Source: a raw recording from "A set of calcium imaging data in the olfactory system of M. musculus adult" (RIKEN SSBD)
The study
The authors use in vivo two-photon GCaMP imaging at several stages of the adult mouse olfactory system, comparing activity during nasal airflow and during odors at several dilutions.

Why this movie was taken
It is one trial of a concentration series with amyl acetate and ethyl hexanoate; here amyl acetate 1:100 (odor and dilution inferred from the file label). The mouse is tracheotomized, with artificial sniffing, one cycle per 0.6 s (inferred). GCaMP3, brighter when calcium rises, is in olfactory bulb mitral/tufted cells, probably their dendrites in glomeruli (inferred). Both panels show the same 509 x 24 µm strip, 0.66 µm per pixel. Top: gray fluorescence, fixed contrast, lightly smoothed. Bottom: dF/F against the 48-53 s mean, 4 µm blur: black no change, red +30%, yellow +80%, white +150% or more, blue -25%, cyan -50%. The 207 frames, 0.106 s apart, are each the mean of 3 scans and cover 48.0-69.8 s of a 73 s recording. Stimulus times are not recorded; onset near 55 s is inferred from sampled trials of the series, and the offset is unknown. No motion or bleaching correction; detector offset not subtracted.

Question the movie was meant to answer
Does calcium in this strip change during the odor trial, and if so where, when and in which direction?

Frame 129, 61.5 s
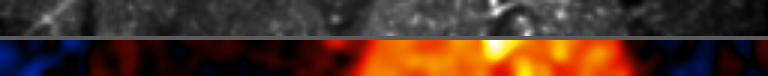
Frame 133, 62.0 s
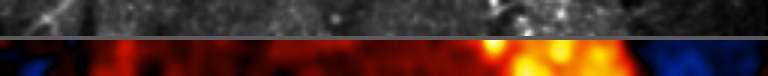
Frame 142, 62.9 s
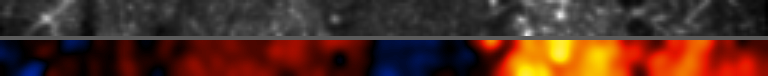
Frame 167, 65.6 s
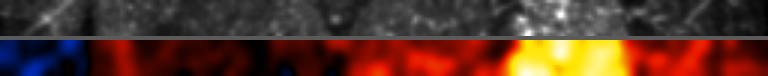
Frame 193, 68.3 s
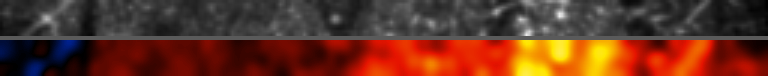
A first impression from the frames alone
Sniff-paced after-discharge that outlasts the odor by more than 8 s in one glomerulus. The middle territory rises to about +145%, collapses during the odor (to about +15% by 61.2 s), then is re-excited from about 61.4 s. It cycles between roughly +60% and +100% until the record ends at 69.8 s. Its neighbour, the second stretch, falls to and below baseline over 62.3-63.6 s, so the odor no longer drives all the responsive glomeruli. The earlier notes report that weaker amyl acetate (1:2700, 1:8100) leaves the middle below baseline afterwards, so the effect appears tied to the strong dose. Guess: its sensory neurons carry a high-affinity receptor, are driven into depolarization block by the strong odor, and fire again as odor leaves the mucus. A network after-discharge is an alternative. Long input memory confined to one glomerulus would distort the next trial in a concentration series.

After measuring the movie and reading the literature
Smell glomerulus restarts, half a sniff late
In one trial in one mouse, after a strong dose of amyl acetate apparently ended, one olfactory-bulb territory came strongly back on for at least 8 seconds and pulsed with every sniff, but about half a sniff out of step with nearby territories that the odor did not excite.

The main limits come first. The strong dose was given in one available trial in one mouse, there is no valve trace, and no test of cause can be run on these files.

Amyl acetate 1:100 excites three neighbouring territories from about 55 s and suppresses the airflow rhythm on the left. At about 61.1 s the left rhythm steps back up, and a similar event occurs in 5 of 5 movies, so I infer that the odor ends there.

The first reader's description of the middle is correct. It rises to +134%, collapses to +17%, then returns and cycles between about +54% and +107% until the file ends. The pulses follow the 0.6 s sniff, hardly decline and keep the odor's spatial pattern. Frame averaging, drift and display scaling cannot produce this; the excerpt only hides its end.

'One glomerulus' is wrong. The end stretch and the neighbour also return, in 3 of 3 amyl acetate trials. The neighbour returns later at stronger doses (62.8, 63.9, 65.4 s; one trial each). Only the middle's return is limited to 1:100: after weaker doses it sits 7-10% below baseline.

Timing within the sniff adds a point. Relative to the left airflow rhythm, the middle is at +18±12 deg before odor, leads by 42±10 deg during it and lags by 165±3 deg afterwards. The left reference may itself be 20-30 deg late during odor, which weakens the lead but not the later lag. Near-antiphase occurs in 3 of 9 amyl acetate territory-trials: the middle once and the neighbour twice; the end stretch never, and not the neighbour after ethyl hexanoate (2 of 2).

Residual odor acting on inputs that recover from adaptation or silencing is the best account (about 45%). The end stretch shows fade and return at every dose, and the middle joins at the strongest. Against it, the neighbour returns without having faded comparably, the middle does not return at weaker doses that also drove it strongly, and weak ethyl hexanoate delays the end stretch but not the neighbour. Tubing odor (about 20%) and a network release from inhibition (about 22%) remain open. Depolarization block is untested; in the study I opened, neurons lacking OMP were silenced and normal ones were not.

The nearest paper opened reports OFF responses to isoamyl acetate in juxtaglomerular cells and a few glomerular regions. What is left is a dose-limited return lasting at least 8 s, near antiphase with airflow. An 'odor afterimage' paper and the likely source paper could not be read, so this is a new case of a known kind. Repeating 1:100 with a photoionization trace, and stopping airflow after offset, would decide.

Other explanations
1. Odor lingering in the tubing or leaking past the valve (about 20%). For: strongest dose only, airflow-locked. Against: the left territories recover at 61.1 s and the neighbour falls below baseline, so concentration dropped sharply. A low leak onto a sensitive channel is not excluded.
2. Bulb network effect: release from lateral inhibition, or after-discharge (about 22%). For: the middle rises as the neighbour falls; pulses near antiphase could be dips imposed each sniff on raised activity. Against: the middle stays high while the neighbour recovers from 65 s, and at weaker doses the neighbour falls without the middle returning.
3. Odor at full strength to the end of the file (about 3%). Against: a common event near 61 s in 5 of 5 movies.
4. Motion, focus, bleaching, saturation, averaging or display artefact (about 2%). Against: sub-pixel drift, preserved pattern, different phases in the same frames.
5. A one-off event in this trial, or other (about 8%): 1:100 was not repeated.

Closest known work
Nearest opened: PMC3578271 (passages). OFF responses to isoamyl acetate offset in juxtaglomerular cells (3% of responders) and 2% of glomerular regions. Same: calcium rise at the end of an ester odor. Left as new: return after collapse during odor, at least 8 s long, at the strongest dose only, near antiphase with the airflow rhythm.

Others opened:
- PMC4219419 (passages): 15 s odors; tufted cells adapt, mitral cells vary and occasionally show off-responses. No glomerular dose-dependent return in the passages read.
- PMC6397952 (passages): M/T cells signal falls in concentration; single-sniff scale, twofold steps.
- PMC7198493 (passages): sensory neurons lacking OMP are silenced by sustained depolarization; normal ones keep firing under the same stimuli, so this counts partly against block in a normal animal.
- PMC9352350 (passages): rare declines before odor offset, attributed to sensory-neuron adaptation; washing to limit adsorbed odor.
- PMC8369031 (review passages): cites Patterson 2013. PMC13116878 (passages): cites Iwata 2017. PMC5890244 (passages): first-sniff responses only.
- PMC11908152 and PMC4585128 (opened, no matching passages).

Not readable: PMC3761593, Patterson, Lagier and Carleton 2013, '...persist as an odor afterimage', by title probably the nearest of all; PMC3098702, Ghatpande and Reisert 2011. Whether they report dose, re-excitation or phase is not tested.

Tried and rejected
- 'One glomerulus only': rejected; the end and second territories also return.
- 'After-activity only at the strong dose': true for the middle, false for the other two.
- 'All after-activity is phase-shifted': rejected; 3 of 9 amyl acetate territory-trials, end 0 of 3.
- Motion or focus: drift at most 0.6 enlarged px.
- Absolute phase at 1.64 Hz: drifts from a frequency error; replaced by phase relative to the left territories. It still suggests the left reference runs 20-30 deg late during odor.
- Gray-panel dF/F: inflated; colour panel preferred.
- Middle phase after weaker doses: too small to use (amplitude 0.00-0.03).
- Raised baseline in the next trial: not testable, that trial was not offered.
- Ten searches found no match for the phase change; limited, since the likely source and the afterimage paper could not be read.

